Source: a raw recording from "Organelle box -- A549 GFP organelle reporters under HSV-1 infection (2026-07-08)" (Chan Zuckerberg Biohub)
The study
Live human A549 lung adenocarcinoma cells, each well carrying one GFP-tagged organelle marker, are left uninfected or given mCherry-tagged herpes simplex virus 1 (HSV-1) at MOI 3 and imaged on a spinning-disk confocal.

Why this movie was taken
It is one of 32 infected fields (wells B2, C2) filmed with this marker, alongside 18 uninfected control fields (A2, D2); it was not chosen for what it shows. Top left: GFP-TOMM20, mitochondrial outer membrane, as a maximum projection that may not span the cells' whole depth. Top right: label-free phase, one plane. Bottom left: viral mCherry, which fills infected cells, one plane. Bottom right: Hoechst (DNA), one plane. Seven frames at 0, 3, 6, 9, 12, 15 and 18 h after virus was added; 0.351 µm per pixel in the archive's description. Cells can move, divide or detach unseen between frames. Fluorescence is reduced in size, with gamma 0.7 and fixed contrast; the brightest parts can saturate. Bleaching, drift and focus are uncorrected. Fields of one well may overlap and are not independent replicates.

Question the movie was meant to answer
What, if anything, changes in the mitochondrial marker, cell shape, viral mCherry and nuclei over 18 h after virus is added, and how does this compare with uninfected fields?

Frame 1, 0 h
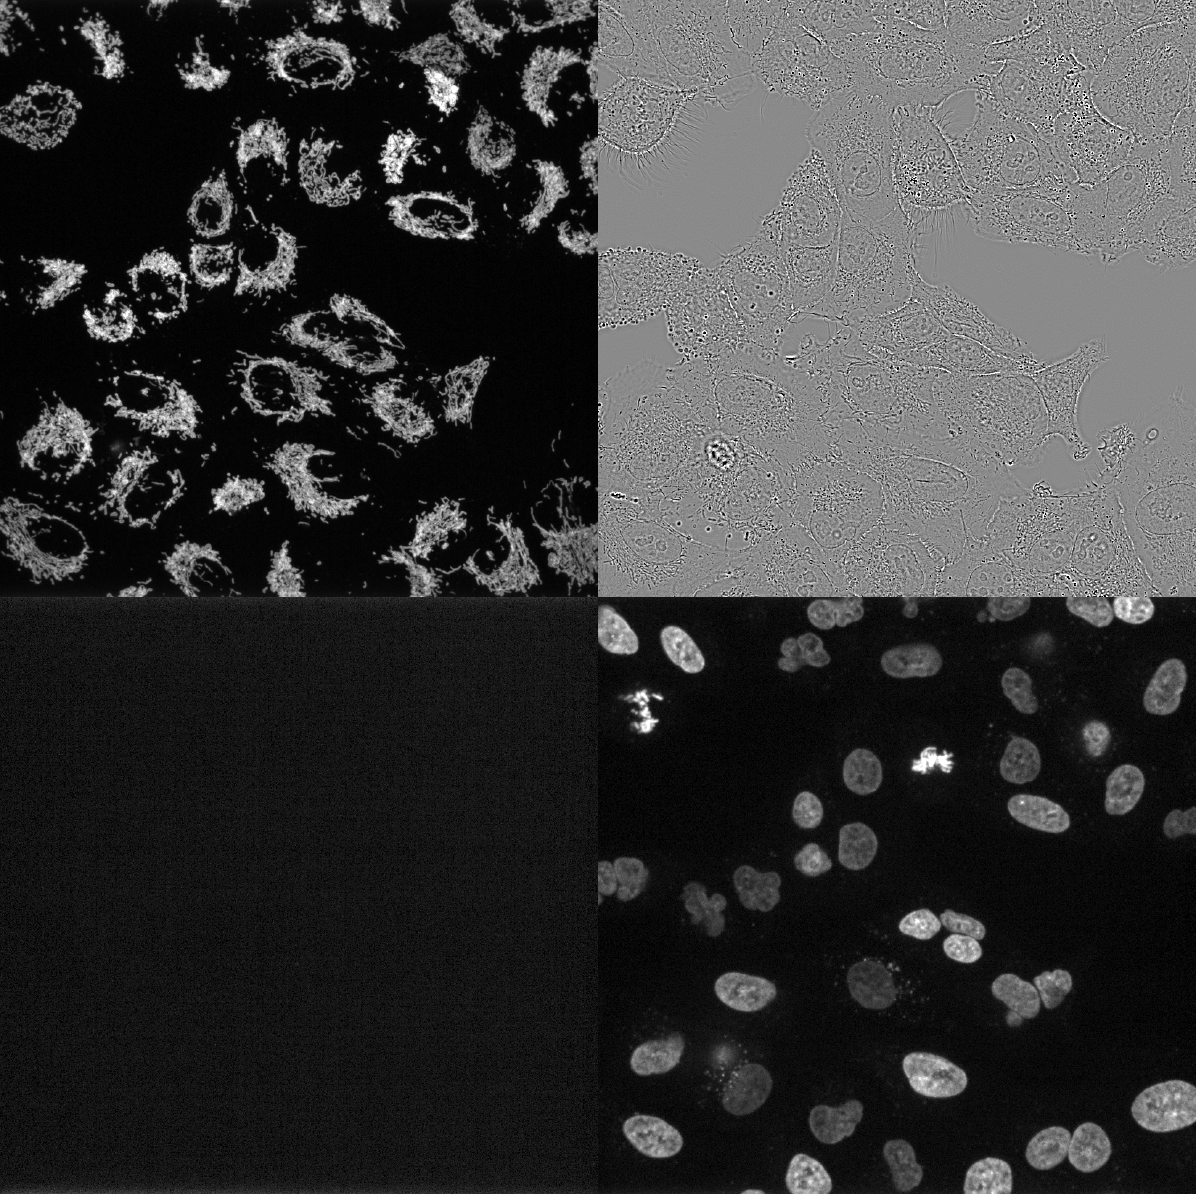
These A549 lung adenocarcinoma cells carry GFP-TOMM20, an import receptor on the mitochondrial outer membrane, so the marker reports where mitochondria lie and how they are shaped. Microtubule transport, fusion and fission normally keep that network arranged around the nucleus. HSV-1 has just been added. In other work, its capsids travel along microtubules to nuclear pores, and viral DNA is transcribed and replicated in the nucleus, which can reorganise chromatin, the cytoskeleton and organelles. The experiment asks whether these mitochondria change as viral mCherry appears.

No cell yet makes detectable mCherry, as expected before viral gene expression, so this frame serves as the field's own baseline. The cells lie flat in a patchy epithelial sheet with open gaps. Most mitochondria are threadlike and packed into perinuclear rings or one-sided crescents, with a few short pieces toward the periphery. Interphase nuclei are mostly smooth ovals with textured chromatin, but several are lobed, so lobing alone cannot later be blamed on the virus. Two cells are in mitosis, probably prometaphase: their chromosomes are condensed into irregular clusters, and fine retraction fibres anchor their edges. The population is therefore still cycling. One granular, rounded body with blurred DNA is probably a dying cell or its remains.

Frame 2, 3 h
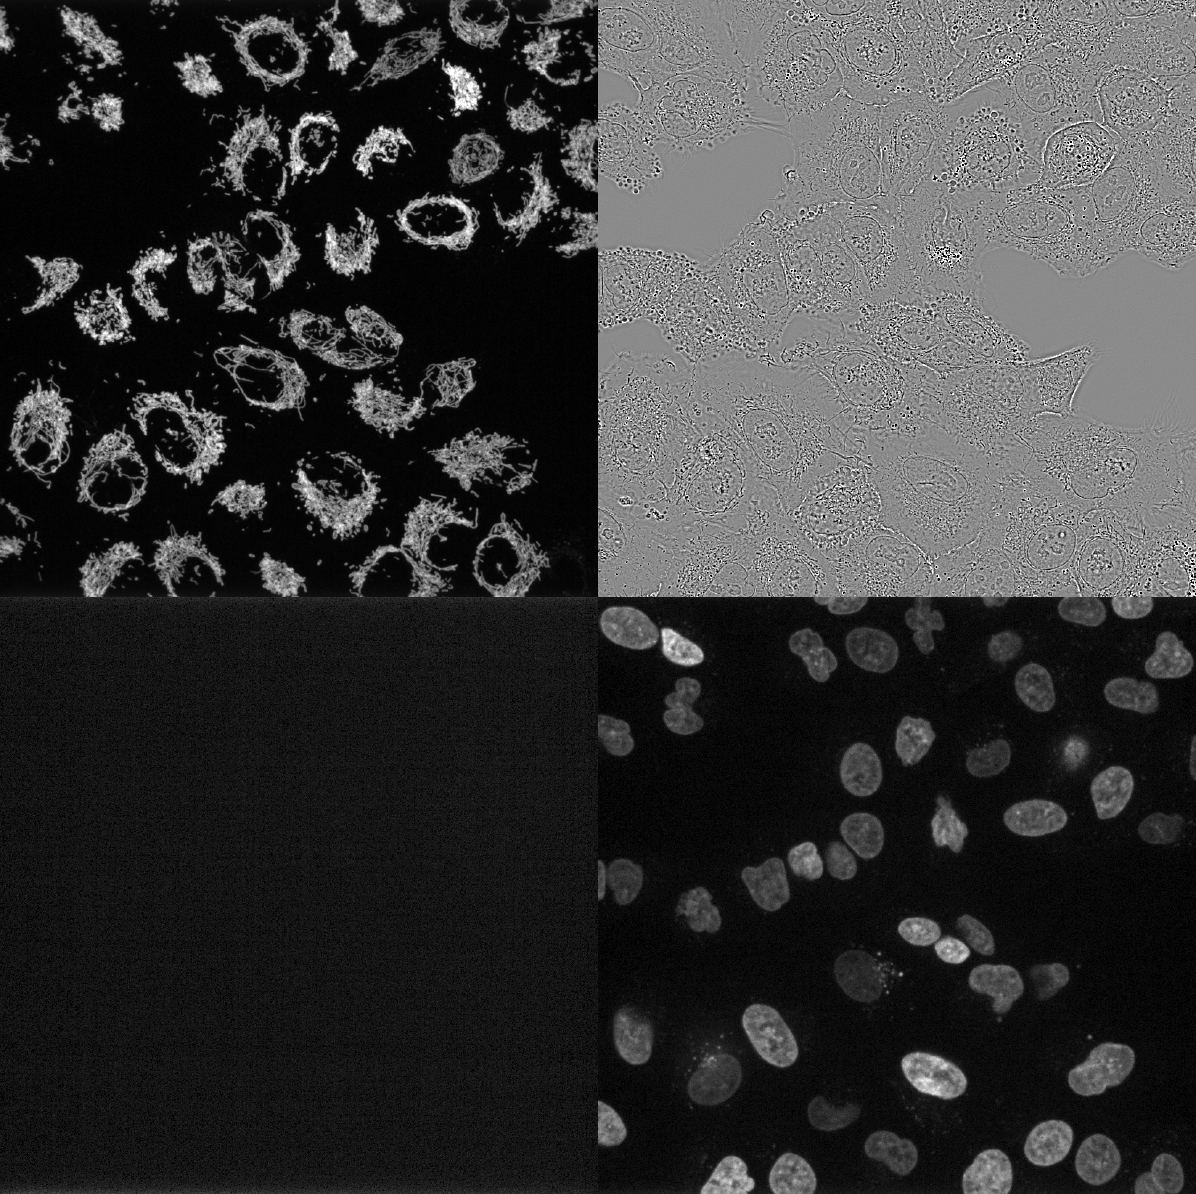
The cells still behave as a healthy, cycling and moving population, with no visible sign of infection. The two mitotic cells have apparently left mitosis: no condensed chromosomes remain, and their retraction fibres are gone. Near each former position lie two interphase nuclei with separate mitochondrial groups, probably daughter cells that respread, although division itself fell between frames. Several neighbours have shifted, consistent with ordinary motility.

TOMM20-labelled mitochondria remain threadlike and perinuclear. Some cells, including one near the centre, now show longer, looser threads around the nucleus, while others keep dense crescents. Fusion and microtubule transport could do this, but so could cell spreading, so it is not yet a viral effect.

Viral mCherry remains undetectable. HSV-1 can begin early transcription within this time in other cells, but reporter protein must accumulate and mature before it is seen, so absence of signal does not rule out entry. One cell near the open gap's upper edge has rounded, its DNA blurred; it may be approaching mitosis or just lifting out of the focal plane.

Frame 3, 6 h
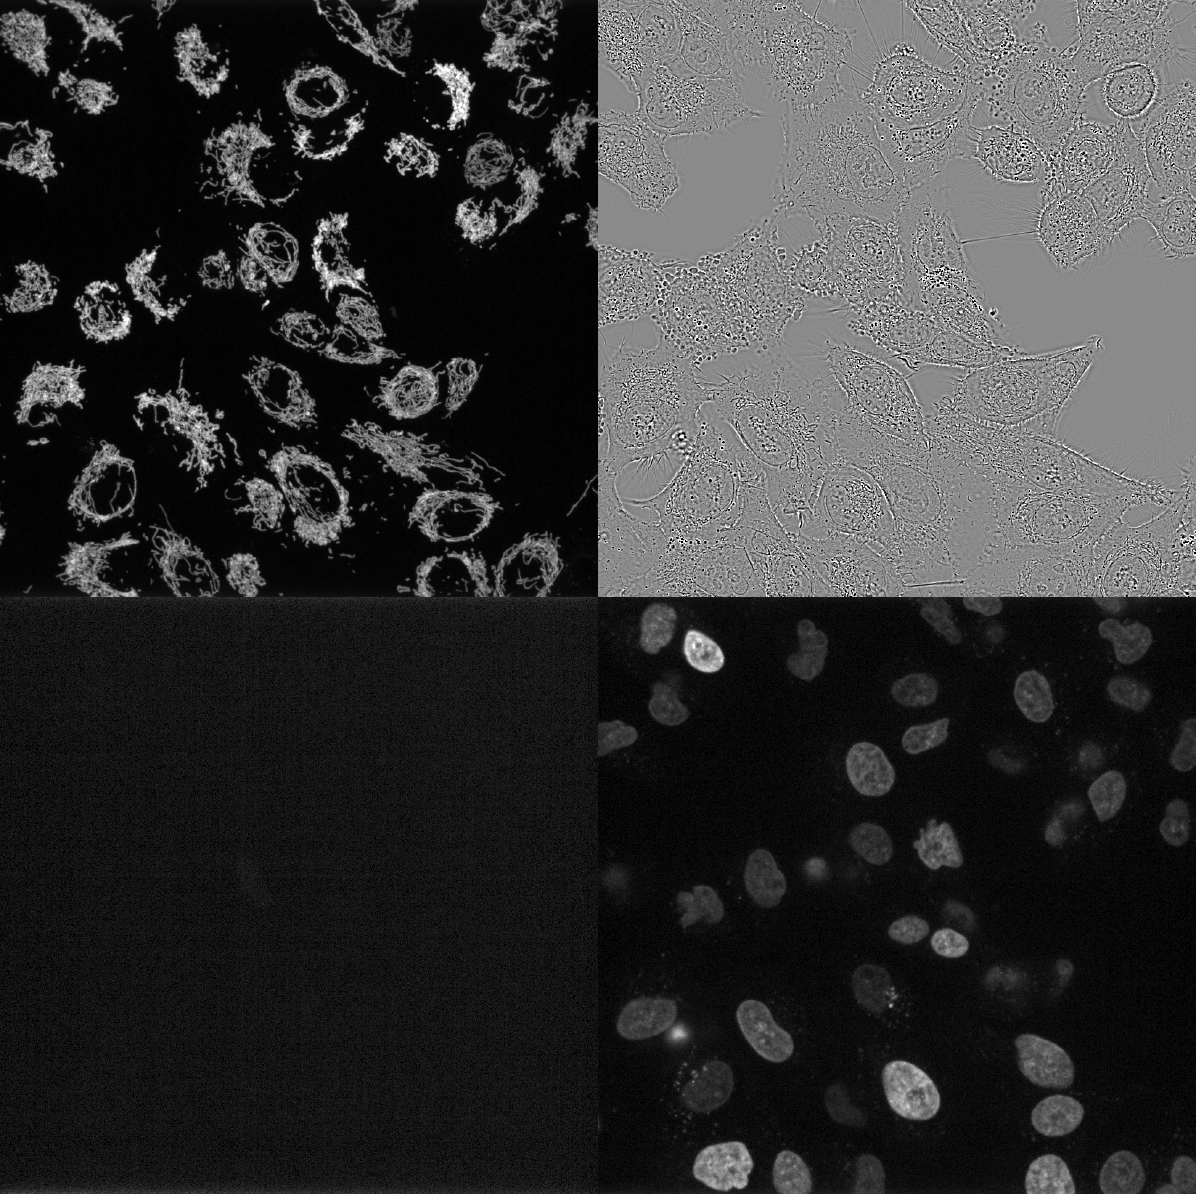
The cells are beginning to pull in from one another. In phase, the gaps have widened, several edges are sharper and more angular, and fine fibres and a long tether remain, as when a cell contracts while still attached at points. Cells now cover about 83% of the field, down from 88% at 3 h, whereas in three uninfected fields the sheet keeps spreading over the same interval. Ordinary motility alone is therefore a poor explanation; an early HSV-1 effect on actomyosin tension or adhesion is more likely. One cell near the upper gap is now smoothly rounded, and more nuclei are blurred, consistent with cells thickening or lifting out of the Hoechst plane.

A very faint, elongated mCherry patch, about nucleus-sized, may mark the first cell making detectable viral protein. It is barely above background and needs confirmation. No nucleus lies in a detectably mCherry-positive cell, so contraction comes before visible reporter.

The mitochondria are joining or gathering rather than fragmenting. TOMM20 outlines longer, looser threads around nuclei, stretched into parallel strands in one elongated cell, and short isolated pieces have fallen from about 13% to 8% of the labelled length since 0 h. Other work reports elongated, more branched mitochondria in HSV-1 infection [PMC11045090, PMC9262197], although retraction of the cell periphery could gather pieces too. The cell that had rounded by 3 h still has one compact mitochondrial group and blurred, uncondensed DNA, favouring lifting over mitosis.

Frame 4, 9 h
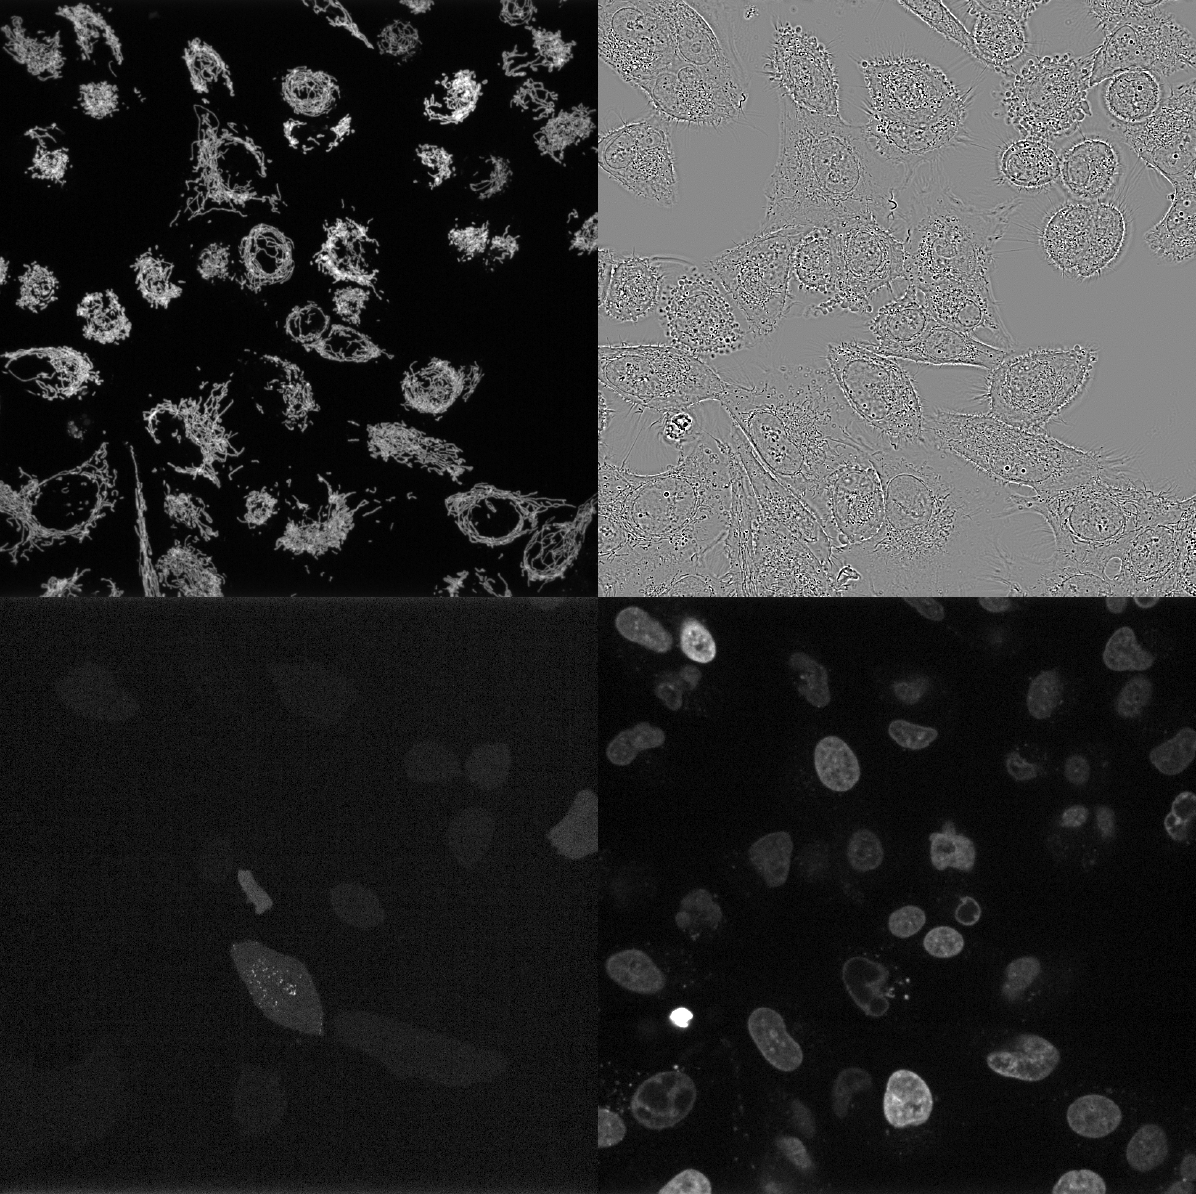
Several cells have now entered productive infection: about 9 of 49 nuclei lie in cells with detectable viral mCherry. It has accumulated unevenly, probably because entry and gene expression started at different times. One of the two brightest cells, spindle-shaped near the centre, carries mCherry throughout plus fine puncta, perhaps aggregates or vesicles. Its nucleus, evenly stained at 6 h, is now a rim around a dark interior with blebs. Other mCherry-positive cells have hollow or mottled nuclei, as expected where HSV-1 replication compartments push host chromatin outward [PMC6832731], though no compartment marker is imaged.

Beside the upper gap, three bodies have rounded on retraction fibres. Two are single cells with faint mCherry; the third is a pair of abutting cells, with two nuclei and two mitochondrial groups, and only one partner is faintly positive. The neighbour that rounded by 6 h is also still negative, so rounding does not require detectable mCherry.

Mitochondria respond variably: the spindle cell's perinuclear threads have become shorter, one-sided pieces and rounding cells hold compact clumps, yet a faintly positive cell keeps a long network, and long loose threads still dominate the field. Cell shape and infection stage may both contribute.

The 6 h mCherry patch is real but small, with no clear nucleus, so it may be a cell fragment. The granular body present since 0 h now shows one compact, intensely stained DNA ball, supporting a cell that was already dying before infection could act.

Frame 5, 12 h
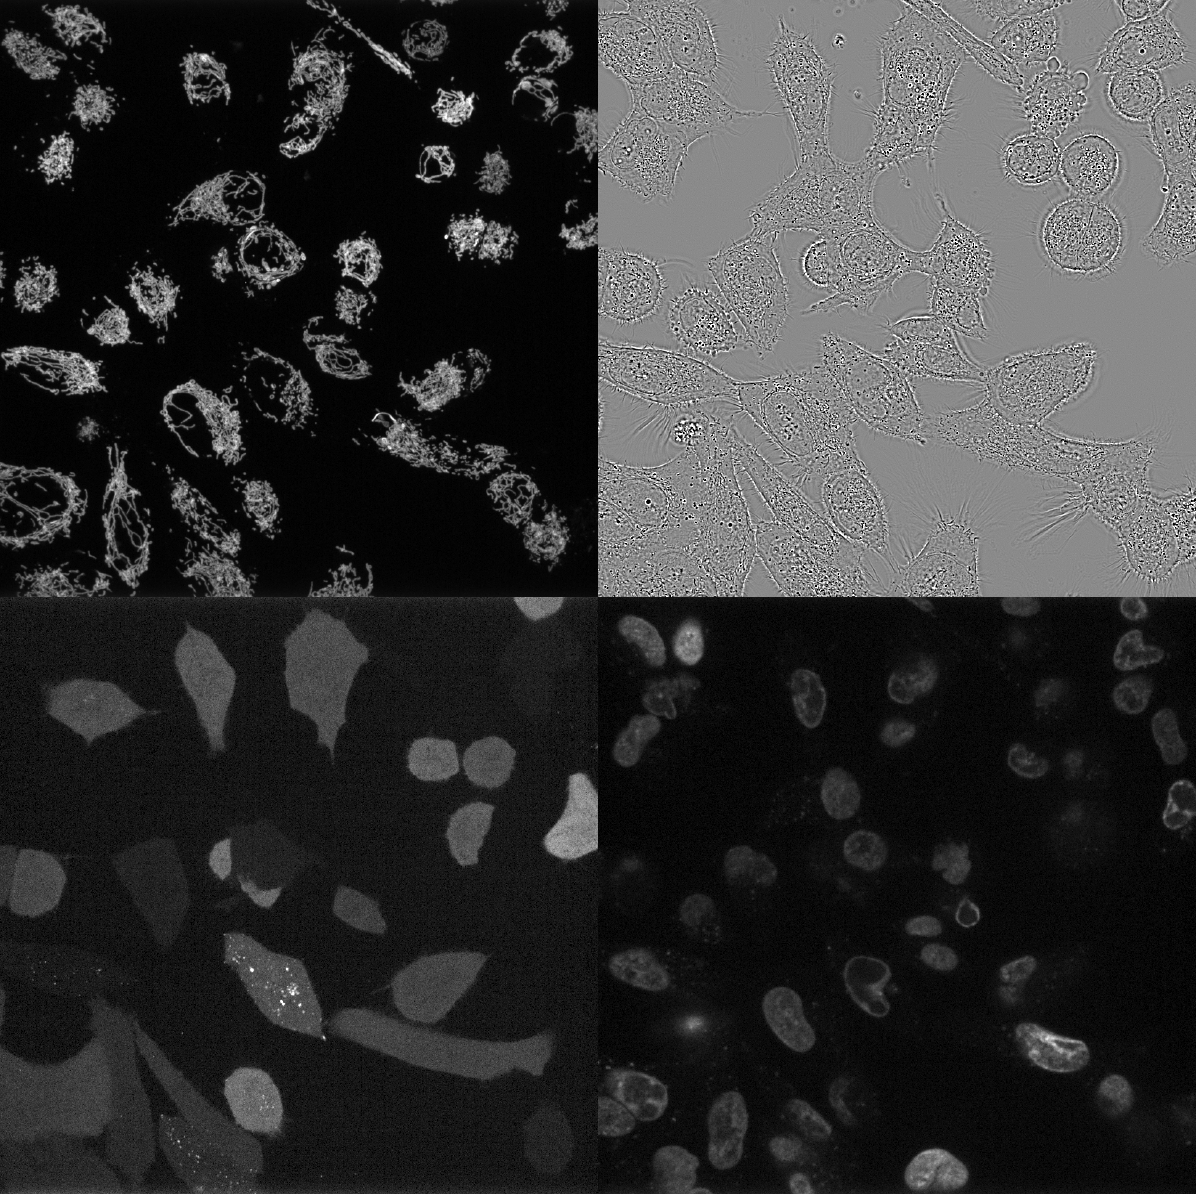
Productive infection has become detectable in over half of the cells, about 27 of 46 nuclei against 9 of 49 at 9 h. Cells that were barely positive then now contain clear viral mCherry, consistent with staggered first-round expression catching up, although secondary spread cannot be excluded. Puncta in the spindle-shaped cell have grown larger and brighter, and other cells now have them.

The sheet is pulling apart. Angular cells stay joined by narrow bridges and retraction fibres, probably reflecting altered actomyosin tension and adhesion. The rounded bodies by the upper gap remain attached, and in the abutting pair one partner is bright while the other stays dark. Their neighbour is blebbing without detectable mCherry; this could be contraction or early death, and cannot yet be assigned to the virus.

Mitochondria are shortening in some infected cells: the long cell right of centre has exchanged dense threads for scattered pieces as its chromatin gathers at the nuclear edge. Increased fission or reduced fusion could explain this. Yet a large positive cell with a hollow nucleus keeps long threads, so mCherry and nuclear remodelling do not by themselves predict fragmentation. A cell without clear mCherry has also drawn its mitochondria inward, but a dark cell may already be infected below detection, so this does not show that compaction is independent of the virus.

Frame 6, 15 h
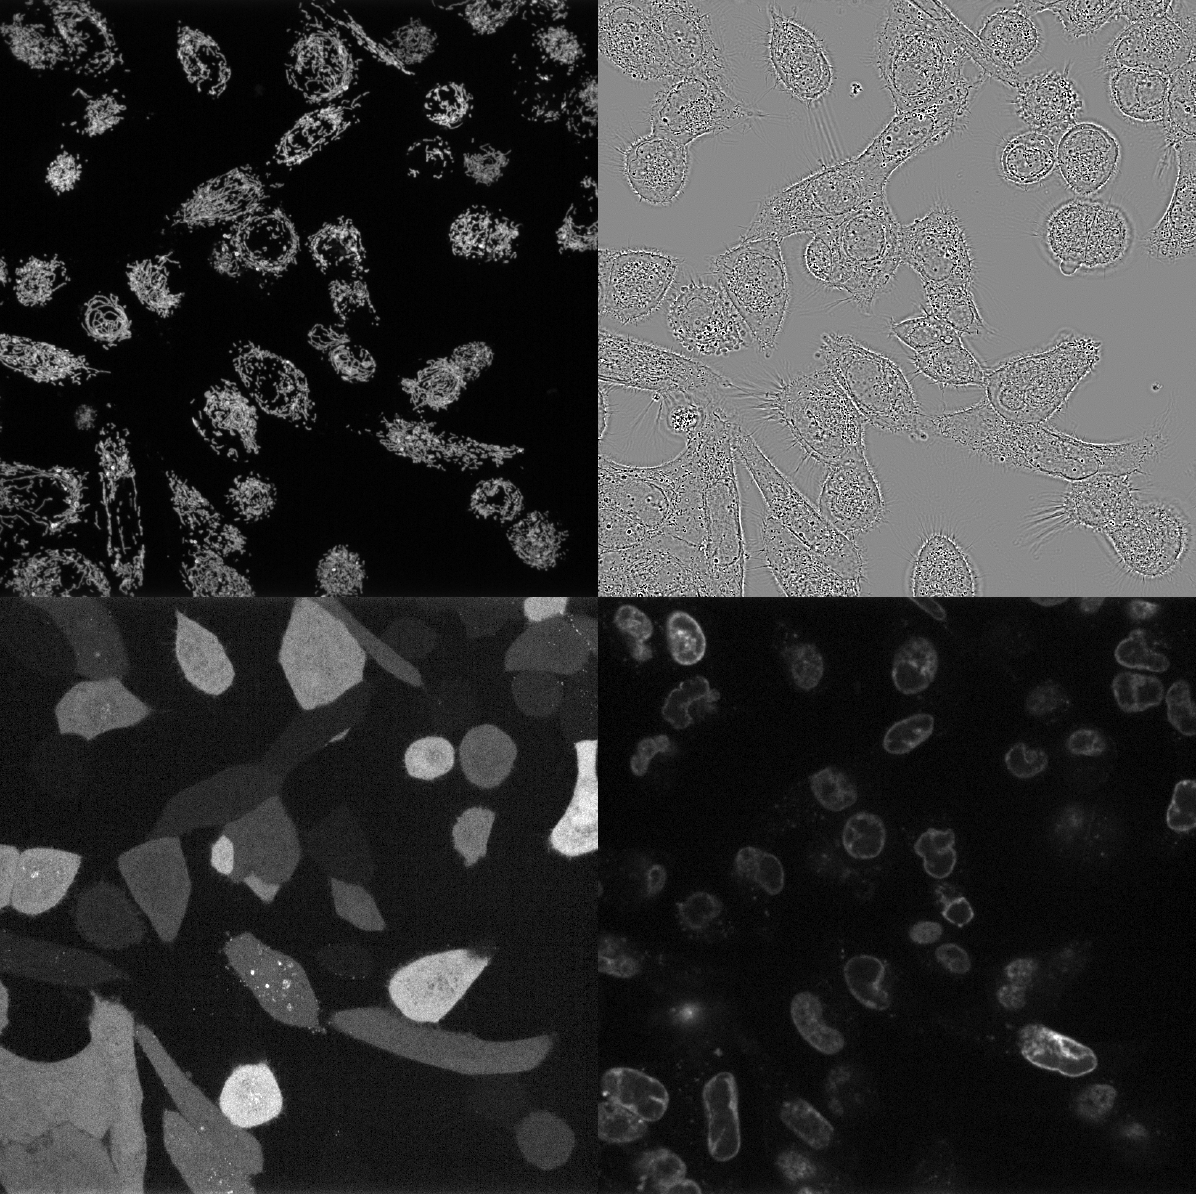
Infection is now near field-wide, with about 45 of 52 nuclei in mCherry-positive cells, and early-positive cells are moving deeper into the viral programme. mCherry rises sharply in several cells, especially the teardrop cell right of centre and the round one below it, and weakly fills cells that were negative at 12 h. These late cells could be slow first-round infections or secondary spread. The teardrop cell was dark at 9 h and now far outshines the punctate cell, which gains little diffuse signal and whose puncta hold about the same size and brightness as at 12 h. Start time therefore does not set final reporter level.

Chromatin now lines the rim of many more nuclei, consistent with expanding replication compartments. Mitochondria follow: in the large lower-left cell, long threads survive near the nucleus but many shorter, scattered pieces have appeared, so its network was delayed rather than spared. The narrow cell beside it keeps long parallel strands along its sides while one end has broken into pieces. Some faintly positive cells keep threads, favouring a stage-dependent loss of fusion or gain of fission, although rounding may contribute.

Contraction continues, with one upper cell detaching from its neighbour and trailing retraction fibres. The cell blebbing at 12 h has lost its large blebs and persists as a rounded cell with mCherry only just above background, favouring transient blebbing over death.

